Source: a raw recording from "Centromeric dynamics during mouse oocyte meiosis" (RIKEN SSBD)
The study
The collection holds confocal time-lapses of mouse oocytes in meiosis, concerning SUMO, PIAS ligases, Sgo2 and PP2A at centromeres, and centromeric cohesion.

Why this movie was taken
It is one of several recordings of oocytes expressing mEGFP-PIAS1(dn), the dominant-negative C350S form of this SUMO ligase; others show mEGFP-PIAS1. It was not chosen for what it shows and may be uneventful. Left panel: fluorescence, a maximum projection of 10 planes 2.7 µm apart, with the fusion in green and H2B-mCherry (chromosomes) in magenta. Right panel: transmitted light, middle plane only. There are 105 frames, about 9.46 min apart, from 0 to 983.3 min; 0.094 µm per pixel, field 30 µm. The stage at the first frame is not recorded. The projection hides depth, so objects at different heights can overlap. Contrast is fixed per channel for this movie alone, so a weak channel can show mostly background; images are smoothed (gamma 0.8) and bleaching is uncorrected. Whole-field jumps are probably the microscope re-centring on the chromosomes. Three frames are missing and black.

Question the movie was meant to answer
Not stated; presumably, where is mEGFP-PIAS1(dn) over time, and how do the chromosomes behave in an oocyte expressing it?

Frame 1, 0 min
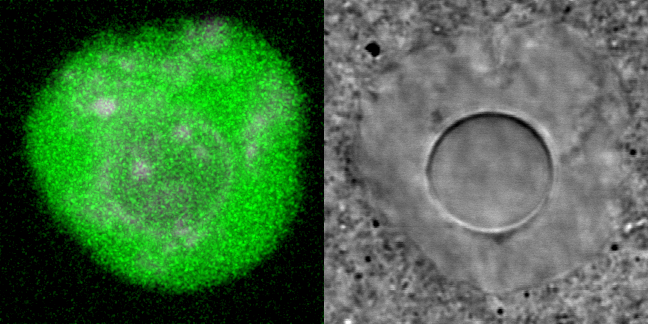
This is a fully grown-looking mouse oocyte still arrested in prophase of meiosis I, its germinal vesicle (the oocyte nucleus) intact. The nucleus, roughly 26 µm across, excludes the granular cytoplasm and encloses one large, round nucleolus about 11 µm wide, which is compact and probably transcriptionally quiet.

mEGFP-PIAS1(dn) has been imported and fills the nucleoplasm. It is dimmer over the nucleolus, which seems largely to exclude it; the residual signal there may come from nucleoplasm above and below in the projection. The cytoplasm is near background. No centromeric foci stand out, though abundant soluble protein could mask them. H2B-mCherry marks decondensed chromatin in scattered patches, with denser clumps and a faint rim around the nucleolus, suggesting at least partial perinucleolar chromatin.

In mouse oocytes, high cAMP keeps CDK1 inactive; once CDK1 activates, the envelope breaks down, bivalents condense and a spindle assembles. Separase then cleaves arm cohesin, while Sgo2–PP2A protects centromeric cohesin so sister chromatids stay paired until meiosis II. PIAS1 promotes SUMO attachment; the C350S mutant presumably lacks ligase activity and competes with the endogenous enzyme. The recording can show where this mutant goes and whether chromosomes condense, align and separate, but not SUMO levels themselves, nor, without a control, what the mutant causes.

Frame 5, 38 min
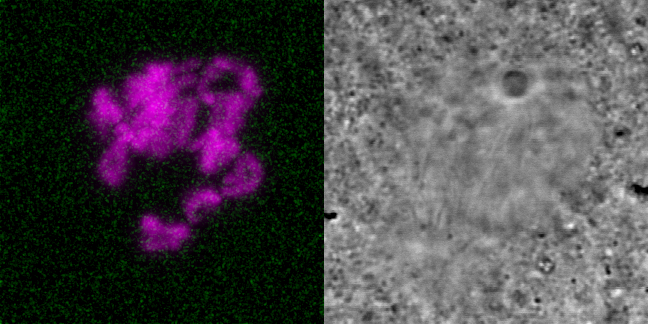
The oocyte has resumed meiosis: its germinal vesicle has broken down, abruptly, between 28 and 38 min. Little changes through 19 min. By 28 min H2B-mCherry has gathered into denser strands along the nuclear periphery and around the nucleolus, which has shrunk from about 11 to 9 µm. The nucleus still holds most of its mEGFP-PIAS1(dn), but it has dimmed by roughly a fifth while the cytoplasm has brightened slightly, so the barrier may already be starting to leak. Condensation and nucleolar disassembly are therefore under way before the barrier collapses, as expected if CDK1 activity is rising.

By 38 min the nuclear pool is gone and the fusion's signal in the former nucleus has fallen nearly twentyfold, while the surrounding cytoplasm is about twice as bright as in the nucleate oocyte. Escape into a cytoplasm probably more than twentyfold larger explains this by dilution; wholesale degradation is not needed. No centromeric foci appear, even with the soluble pool dispersed, so any bound fraction is below detection at this contrast.

The chromosomes are now thick, partly clumped bodies, some looped, plausibly ring-shaped bivalents. A 2.5 µm sphere is probably the nucleolar remnant, lying in a granule-poor zone whose faint streaks could be early microtubules or membrane remnants.

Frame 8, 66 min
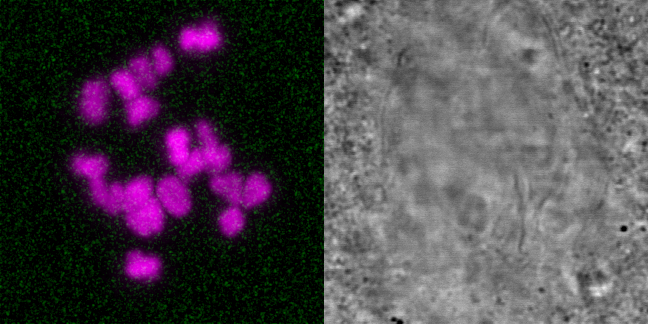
The oocyte is in early prometaphase I: its bivalents are compacting, coming apart from one another and dispersing. At 47 min one still forms an open ring about 5 µm long; by 57 min the body in that position is a compact, two-lobed bar, as expected if condensin shortens the arms while chiasmata hold the homologs together. The central H2B-mCherry clump resolves into separate bodies mostly 3–4 µm long, and by 66 min the set spreads over about 24 µm, up from 18, around gaps in its middle. In other mouse oocytes, growing microtubules push chromosomes onto the surface of a microtubule ball; that probably happens here, but no microtubule label shows it.

The nucleolar remnant shrinks by 47 min and is hard to identify afterwards. The granule-free zone enlarges and elongates, bordered by long, wavy lines that look like folded membrane, favouring envelope or ER remnants over microtubules for the earlier streaks.

mEGFP-PIAS1(dn) stays dim and dispersed through the cytoplasm, without detectable centromeric foci.

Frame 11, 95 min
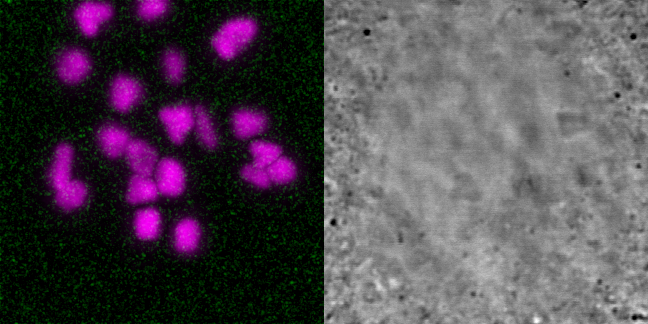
The oocyte stays in prometaphase I, with its bivalents individualised but not yet gathered toward an equator. Most of the separation occurs by 76 min, when the chain of touching H2B-mCherry bodies on one side of the set breaks up. Afterwards neighbours shift only modestly, and some come back together, as in the trio at one edge. By 95 min nearly 20 compact bodies, mostly 3–4 µm long, can be distinguished, close to the mouse's 20 bivalents, though overlap and the field edge make the count approximate. The set has widened from about 18 to 23 µm in its narrower direction, so it is now rounder, with no plate or spindle axis. Weak, unstable kinetochore attachments and microtubule pushing probably dominate at this stage.

The folded membrane lines fade by 85 min. Remnants may be dispersing, but a focal shift could also hide them. The granule-poor zone persists around the chromosomes.

mEGFP-PIAS1(dn) still shows no centromeric signal above background.

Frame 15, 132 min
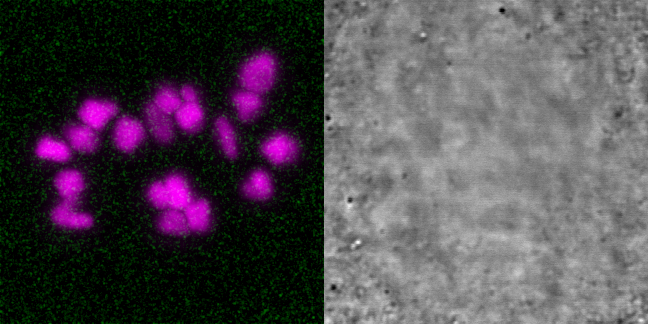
The oocyte's bivalents are starting to order themselves in prometaphase I. The H2B-mCherry set flattens along one direction, from about 23 µm to 17 µm between 104 and 132 min, while the perpendicular extent stays near 24 µm. The shortening is progressive, and between 123 and 132 min the outlying bivalents on one side draw inward by a few micrometres to join their neighbours. The bodies now form an arc facing a tight cluster of about four, around a chromosome-poor centre.

This resembles the prometaphase belt of other mouse oocytes, in which bivalents move over the surface of the spherical spindle and collect around its future equator before biorienting [PMC12457643]. Kinesin pushing on chromosome arms and lateral kinetochore contacts could drive such movement. An oblique belt would project as this flattened ring, but rotation of the whole set could contribute, and without a microtubule label neither is proven.

No bivalent has visibly separated into homologs, and mEGFP-PIAS1(dn) remains weak and diffuse.

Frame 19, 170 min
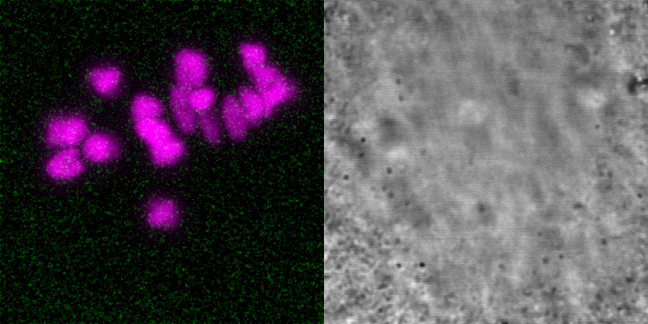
The oocyte's bivalents now collect into an oblique band, consistent with a forming spindle equator. The tight group of about four that faced the arc closes most of a roughly 9 µm gap by 161 min. By 170 min the band is about 24 µm long but only some 11 µm deep, and the hollow centre has largely filled. One bivalent detaches from the group by 151 min and ends up about 6 µm from it, so congression is uneven.

By 161–170 min several bivalents are elongated roughly parallel to one another and across the band, as expected if opposing kinetochore pulls, resisted by chiasmata, are starting to align and stretch them along a spindle axis. Edge-on viewing could mimic both the band and this elongation. If the set is turning, the belt may simply look narrower, although the loss of one member from the group shows that bivalents also move independently.

mEGFP-PIAS1(dn) still forms no detectable centromeric foci, and no homologs have visibly separated.

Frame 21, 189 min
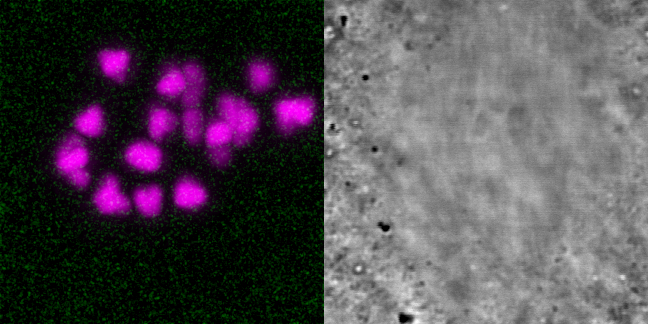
The oocyte remains in prometaphase I, and its bivalents have loosened from the band rather than tightening into a plate. The H2B-mCherry set is still about 24 µm long but now about 16 µm deep. A stacked group in the band's middle resolves into separate bodies by 180 min. By 189 min the stray bivalent appears to lie in a row of three, so its neighbours have probably moved toward its level.

Many bodies now look rounder, although the dimmer, possibly deeper ones remain elongated and parallel. A belt tilting to a more face-on view would both widen the set and foreshorten its bivalents. The regrouping around the stray suggests independent movement too, probably from kinetochore attachments that are still changing. This weakens the earlier reading: the compact 170 min band was probably partly an edge-on view, not steady congression.

No homologs have visibly separated, and mEGFP-PIAS1(dn) stays weak and diffuse.

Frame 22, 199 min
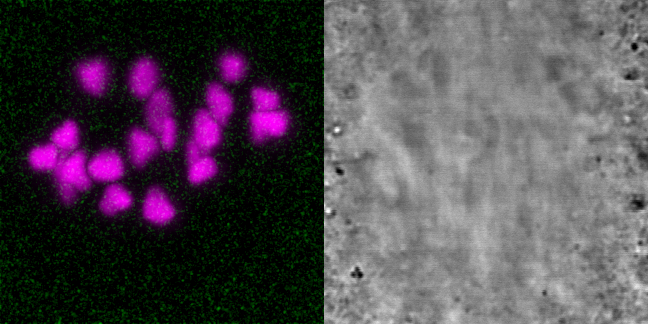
The oocyte is still in prometaphase I, with its bivalents changing neighbours but not gathering into a plate. The H2B-mCherry set stays about 24 by 16 µm, so the loosening seen at 189 min has levelled off, while local order shifts by a few micrometres. The row of three appears to have lost one member, which probably joined the cluster at the near end of the set. At the other side, an overlapping clump resolves into a slanting chain of bivalents.

Several central bivalents are again elongated, roughly parallel and across the set's long axis. Tension between opposing kinetochore attachments, resisted by chiasmata, would do this, although tilt could contribute. Elongation without a narrower band suggests that some bivalents are being stretched before they share one equator. Faint streaks in the granule-poor zone run in a similar direction and could be spindle fibres, but this is uncertain.

About 19–20 bodies remain, with no visible homolog separation; mEGFP-PIAS1(dn) stays weak and diffuse.

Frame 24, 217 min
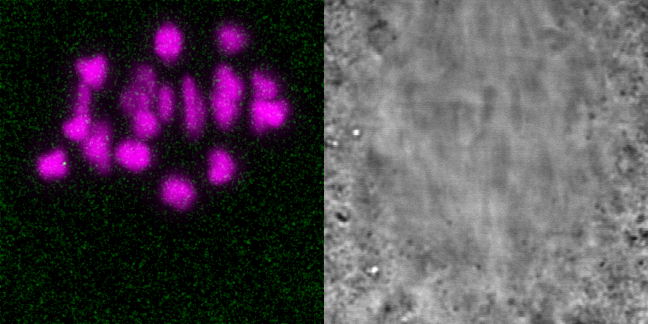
The oocyte's spindle appears to be establishing a common axis, still in prometaphase I: more central bivalents are stretched parallel to one another, while others lie well outside their level. By 208 min one overlapping group resolves into a slender rod beside a thicker elongated body. At 217 min the rod is about 6 µm long and under 2 µm wide, as expected if opposing kinetochores pull on homologs still joined by chiasmata. The thicker body may be two overlapping bivalents.

Faint streaks in the granule-poor zone now run more clearly along the same direction, strengthening the spindle-fibre reading. One outlying bivalent probably moves inward by about 3 µm by 208 min, whereas two on the opposite side drift outward by 2–3 µm relative to their neighbours. Such unequal movements suggest attachments are still being made and corrected. The set remains about 23 by 17 µm, so alignment along the axis precedes plate formation.

A thin H2B-mCherry strand between two bodies is probably a dim, overlapping bivalent, not homolog separation. A lone mEGFP-PIAS1(dn) speck at 217 min could be noise.

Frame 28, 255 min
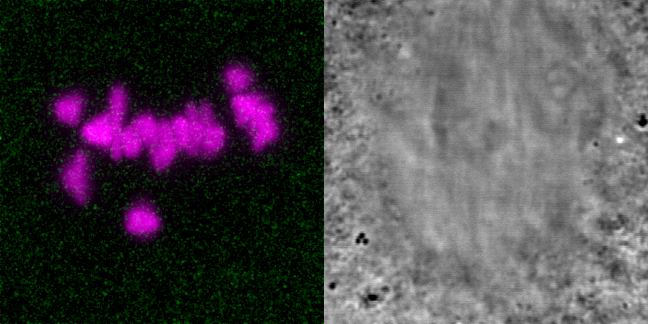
The oocyte's bivalents are gathering, still in prometaphase I: many of them come into a plate-like row across the spindle axis. The open arrangement still seen at 227 min breaks into clusters by 236 min. By 246 min bivalents from both sides have moved toward a shared level, and by 255 min the clusters merge into a row about 13 µm long and 5–6 µm deep. One slender bivalent, about 7 µm long, spans the row along the direction of the faint spindle-like streaks, as expected if opposing kinetochores are stretching it.

The complete row is seen at one time point only, so a stable equator is not established. Turning toward an edge-on view may exaggerate the narrowing, but regrouping and the bivalents left behind argue against rotation alone. One remains some 7–8 µm from the row after its former neighbours join, and others lie off both ends. They probably lack stable bioriented attachments.

No homologs have visibly separated. The mEGFP-PIAS1(dn) speck does not persist, supporting noise, and no clear centromeric foci appear.

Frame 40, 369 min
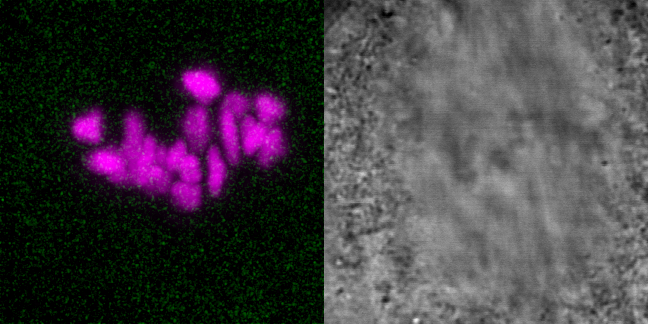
The oocyte is still in prometaphase I: its bivalents come under axial tension but fail to hold a common equator. The 255 min row breaks up by 274 min, and the H2B-mCherry set spreads to about 17 µm deep by 293 min. It shortens to about 12 µm by 331 min, then reshuffles into a notched, irregular band. The 255 min row was therefore transient, or partly a favourable view.

Slender bivalents, some 6–7 µm long, lie parallel to the spindle-like streaks, suggesting that many are bioriented and stretched against their chiasmata. Unequal pulling and repeated attachment correction could still displace them. The stray on one side joins the set by about 331 min, but by 369 min a bright bivalent protrudes opposite the main cluster.

The granule-poor zone is now a broad barrel, consistent with a well-formed spindle, so slow chromosome alignment probably persists after spindle elongation. No homologs have visibly separated; mEGFP-PIAS1(dn) stays weak and diffuse. A sibling oocyte expressing the wild-type fusion also keeps a loose, slowly ordering array for hours, so the disorder cannot be blamed on the mutant.

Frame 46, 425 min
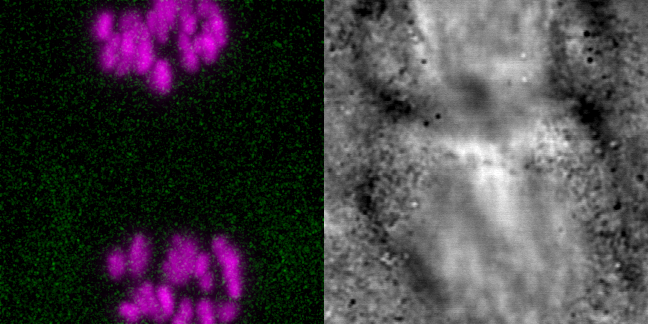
The oocyte has entered anaphase I: between 407 and 425 min its chromosomes divide into two sets moving to opposite spindle poles. Beforehand, the bivalents gradually aligned, with the band tightening from about 14 µm deep at 388 min to 10 µm at 407 min and many bodies stretched along the axis. This is a loose plate, so the earlier disorder did not prevent anaphase.

By 425 min a chromatin-free gap of about 13 µm separates the sets, without visible bridges. APC/C activation probably released separase, which cuts arm cohesin and lets homologs part, while spindle elongation helps drive them apart. Separation comes 6.2–6.6 h after breakdown, slightly before the 6.6–6.9 h of a sibling oocyte with the wild-type fusion, so the mutant at this level neither blocks nor obviously delays it. Both sets run off the field, so equal segregation and sister pairing cannot be checked.

Granular cytoplasm now pinches in on both sides around bright fibrous material, probably a cleavage furrow around the central spindle, beginning polar body formation. No mEGFP-PIAS1(dn) foci appear at centromeres or the midzone.

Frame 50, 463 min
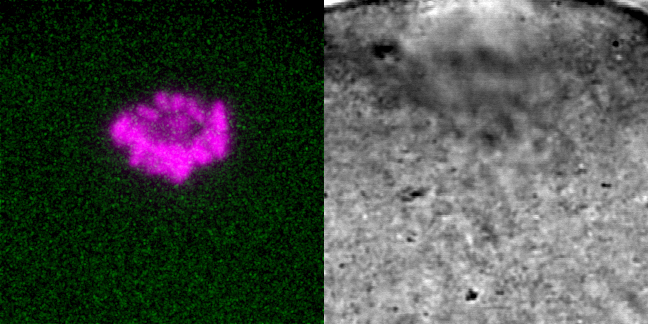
The oocyte is finishing meiosis I, probably in telophase, and the chromosome set it retains is condensing into one mass. By 435 min the view is centred on the set that lies deeper in the oocyte, whose members are still distinct; its sister set, presumably in the forming polar body, is out of view. Between 435 and 444 min these chromosomes draw together into a curved plate about 11 µm wide, bowed toward the oocyte interior. By 454–463 min it appears as a ring with a dimmer centre. Chromosomes arranged around the spindle shaft, seen increasingly tilted, could explain this, though real rearrangement may contribute.

A rounded oocyte surface now lies about 8 µm away across a granule-poor zone, consistent with cytokinesis and a residual midzone, but completed abscission is not shown.

The cytoplasmic mEGFP-PIAS1(dn) signal roughly doubles between 425 and 463 min. Shallower imaging probably contributes, because the view has moved toward the oocyte surface; continuing synthesis could add to it. The chromosomes gain neither nuclear re-accumulation nor foci. Together with the still-compact chromatin, this fits passage toward meiosis II without an intervening interphase nucleus.

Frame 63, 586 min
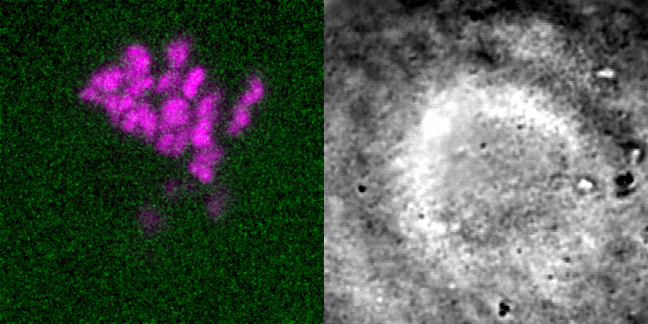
The oocyte has passed straight into meiosis II and is building a second spindle. The retained chromosomes stay packed as a ring through 482 min, then come apart by 501 min into roughly 20 bodies, without visible decondensation. CDK1 reactivation would explain this. They scatter over about 17 µm by 529 min, then order quickly: by 567 min they form an oblique band 6–7 µm deep, with many elongated, two-lobed bodies lying parallel across it. These are probably dyads whose sister kinetochores pull oppositely against centromeric cohesion, the linkage Sgo2–PP2A protects from separase in meiosis I [PMC5612927].

By 586 min the set is about 13 µm deep and its bodies look rounder. Tilt, loosening or both could cause this, so a stable metaphase II is not established. Three faint H2B-mCherry patches outside the set may be polar body chromatin or displaced chromosomes at another depth. A rounded, bright-edged zone about 20 µm wide could be an overlying polar body or the spindle region.

No anaphase II is visible, though single chromatids cannot be excluded. The cytoplasmic mEGFP-PIAS1(dn) signal rises a little further, to about three times its prometaphase I level, but no foci form. In a sibling oocyte the wild-type fusion gains bright foci on the chromosomes from about telophase I, so this mutant appears to lack that recruitment.

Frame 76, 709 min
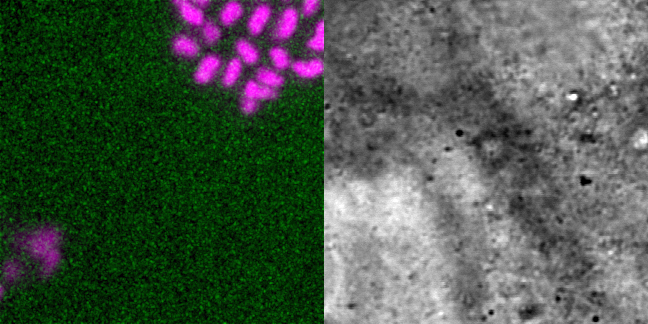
The oocyte is holding in meiosis II with condensed chromosomes and no visible anaphase II. Its set opens by 605 min into a rounded array at least 16 µm wide, in which about 20 bodies can be counted. By 690–709 min many of the bodies in view are compact, about 3 µm long and well spaced, several lying roughly parallel. These are probably dyads with sisters still joined, as expected if centromeric cohesion persists. A metaphase II plate seen obliquely would look like this, but prolonged prometaphase is possible. Later in the interval part of the set is out of view, so alignment cannot be judged, and some single chromatids remain possible.

By 596 min a second group of condensed bodies lies over the rounded, bright-edged zone, so the faint patches at 586 min were most likely polar body chromatin. This group fades and returns several times, as expected if it lies near the limit of the imaged depth. The two groups then separate in projection, from about 2 to over 20 µm, probably through rotation of the polar body relative to the oocyte or spindle drift along the cortex, rather than anaphase.

The cytoplasmic mEGFP-PIAS1(dn) signal keeps rising slowly, without foci on either chromosome group.

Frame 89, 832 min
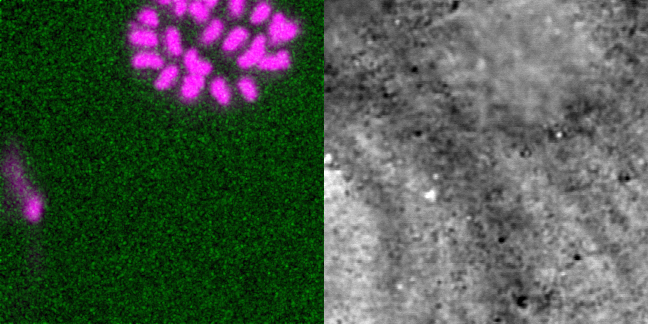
The oocyte holds in meiosis II without anaphase, and its chromosomes now look like a metaphase II plate seen nearly end-on. From 728 min most of the set is in view, as a rounded array about 14–16 µm wide overlapping a circular, granule-poor zone of similar width, probably the spindle viewed down its axis. Many marginal bodies point outward, as expected if telocentric centromeres sit on the spindle while arms radiate around it. A dim body protruding at 728 min no longer does so by 747 min; later shifts among neighbours are only a few micrometres.

About 20–22 condensed bodies are countable, with some cut off. That favours mostly intact dyads and argues against wholesale sister separation, which would give nearer 40, though a few single chromatids remain possible. Emi2 inhibition of APC/C normally maintains this arrest [PMC11811201], and centromeric cohesion appears largely preserved.

The probable polar body chromatin stays apart, appearing drawn-out at 832 min, perhaps through degeneration or tilt. The cytoplasmic mEGFP-PIAS1(dn) signal now levels off, well above its prometaphase I level, and no foci appear on the chromosomes.

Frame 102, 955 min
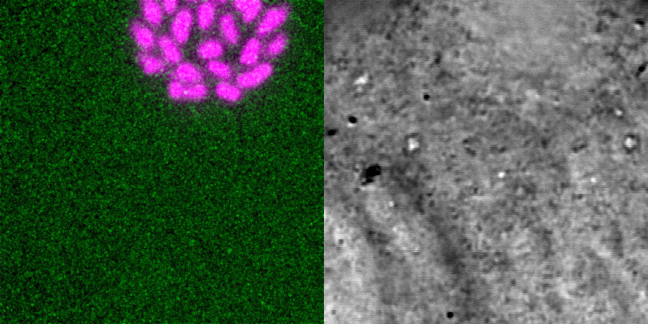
The oocyte is still holding metaphase II, now about 15 h after germinal vesicle breakdown. Its chromosomes keep a rounded array about 14–15 µm wide, close to its earlier size, beside the persistent granule-poor spindle zone. Neighbours shift by a few micrometres, and one cluster at the plate's margin resolves and regroups between 870 and 955 min, so the plate is dynamic but stays together. About 20 bodies remain countable, without a rise toward 40. Cohesion therefore probably still resists spindle tension, although single chromatids remain possible and part of the set is cut off.

At 851 min one side of the plate fades and returns by 870 min, probably because it briefly lay outside the stack. That fits a thin, slightly tilted plate seen nearly end-on.

The probable polar body chromatin is drawn into a diffuse strand some 15 µm long by 889 min, favouring degeneration over tilt alone, then leaves the field. mEGFP-PIAS1(dn) stays evenly spread in the cytoplasm at a steady level and shows no persistent foci; one speck at 955 min could be noise.

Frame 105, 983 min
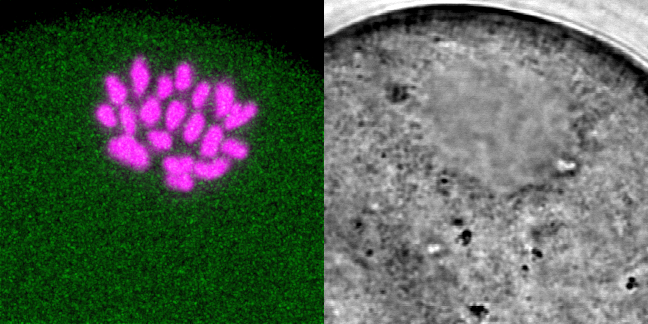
The oocyte ends the recording still arrested at metaphase II, and its whole chromosome set is in view again. About 20 condensed bodies can be counted in an array roughly 15 by 12 µm, allowing for overlap in two edge clusters. That is near the 20 dyads expected and well short of 40 free chromatids, so centromeric cohesion probably still holds nearly everywhere, though a few single chromatids could hide in those clusters. Neighbours regroup by only a few micrometres.

The chromosomes overlie a granule-poor spindle zone of matching size, about 4–5 µm from the oocyte surface. This near-cortical position is typical of metaphase II, where actin normally holds the spindle. Chromosomes, zone and surface enter view together, so field or whole-oocyte movement explains their displacement.

The exterior is dark while the cytoplasm carries a clear, even signal, several times its prometaphase I level. It is probably dispersed mEGFP-PIAS1(dn), with an unknown share of autofluorescence. The chromosomes are no brighter than the cytoplasm around them, and no centromeric foci rise above it.

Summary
The oocyte completed meiosis I and stopped at an apparent metaphase II. At 0–28 min its germinal vesicle held mEGFP-PIAS1(dn) and loosened chromatin. Between 28 and 38 min the nuclear barrier failed, presumably through CDK1 activation. The fusion dispersed into the cytoplasm and the chromatin became discrete bivalents.

In prometaphase I the bivalents spread, then formed a loose belt by 132 min. They repeatedly gathered and loosened, as in the transient row at 255 min, while many stretched along the probable spindle axis. Microtubule pushing, kinetochore pulling and attachment correction, with chiasmata resisting, would explain this. At 407–425 min the homologs separated, presumably after APC/C released separase to cut arm cohesin.

The retained chromosomes clustered by 463 min, then individualised by 501 min without decondensing. They ordered into a probable second spindle and remained as about 20 bodies until 983 min, without visible anaphase II. In other mouse oocytes Sgo2–PP2A protects centromeric cohesin from separase in meiosis I [PMC5612927]; during the metaphase II arrest, which Emi2 maintains [PMC11811201], restraint of separase rather than robust protection keeps sisters joined [PMC12436617].

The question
Partly answered. mEGFP-PIAS1(dn) fills the nucleoplasm and is reduced over the nucleolus at 0–28 min; from 38 min it is diluted through the cytoplasm and is never enriched on chromosomes. No persistent centromeric foci appear, although weak binding remains possible and no centromere marker is present. In two sibling oocytes the wild-type fusion builds bright foci on the chromosomes from about 460–500 min.

The chromosomes congress unsteadily (132–407 min), separate in anaphase I (407–425 min) and hold in meiosis II (501–983 min). Anaphase came 6.2–6.6 h after breakdown, against about 6.3–7.1 h in two other mutant oocytes and 6.6–6.9 h in one with the wild-type fusion; the second wild-type oocyte showed no anaphase I in the frames checked. The final count of about 20 argues against wholesale sister separation, but not against a few single chromatids or unequal segregation. With so few oocytes, no uninjected control and no SUMO readout, the mutant's effect on SUMOylation, alignment or cohesion cannot be judged.

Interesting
First, the mutant lacks the late chromosomal foci of the wild-type fusion, even though its cytoplasmic pool is clearly visible by then. Stable recruitment may need ligase activity or an intact catalytic domain. I am moderately confident of the difference, less of the cause, because expression and display scaling differ between oocytes. Matched expression with a centromere marker would test it.

Second, the cytoplasmic mEGFP signal rises about threefold from prometaphase I to 586 min and roughly fivefold by 983 min. Part of the jump at 425–463 min probably reflects shallower imaging, but the signal goes on rising with the view near the oocyte surface and rises in sibling oocytes too. Continued translation of the fusion or autofluorescence could cause it. Unlabelled oocytes, fixed-depth quantification and translation inhibition would separate these.

Third, bivalents stretched along a common axis well before they shared an equator, and anaphase followed only a loose plate. A wild-type-fusion sibling also divided from a loose array, so this need not be a mutant effect. Biorientation may precede stable alignment, with a permissive checkpoint; tilt in projection limits confidence. Three-dimensional kinetochore and microtubule tracking with Mad2 imaging would test it.

Fourth, the nucleolus shrank and chromatin condensed by 28 min while the nucleus still retained most of the fusion, with perhaps a small leak. Nuclear CDK1 activity may remodel both before the barrier collapses. Faster imaging with a CDK1 sensor and nuclear-import reporter would test it.

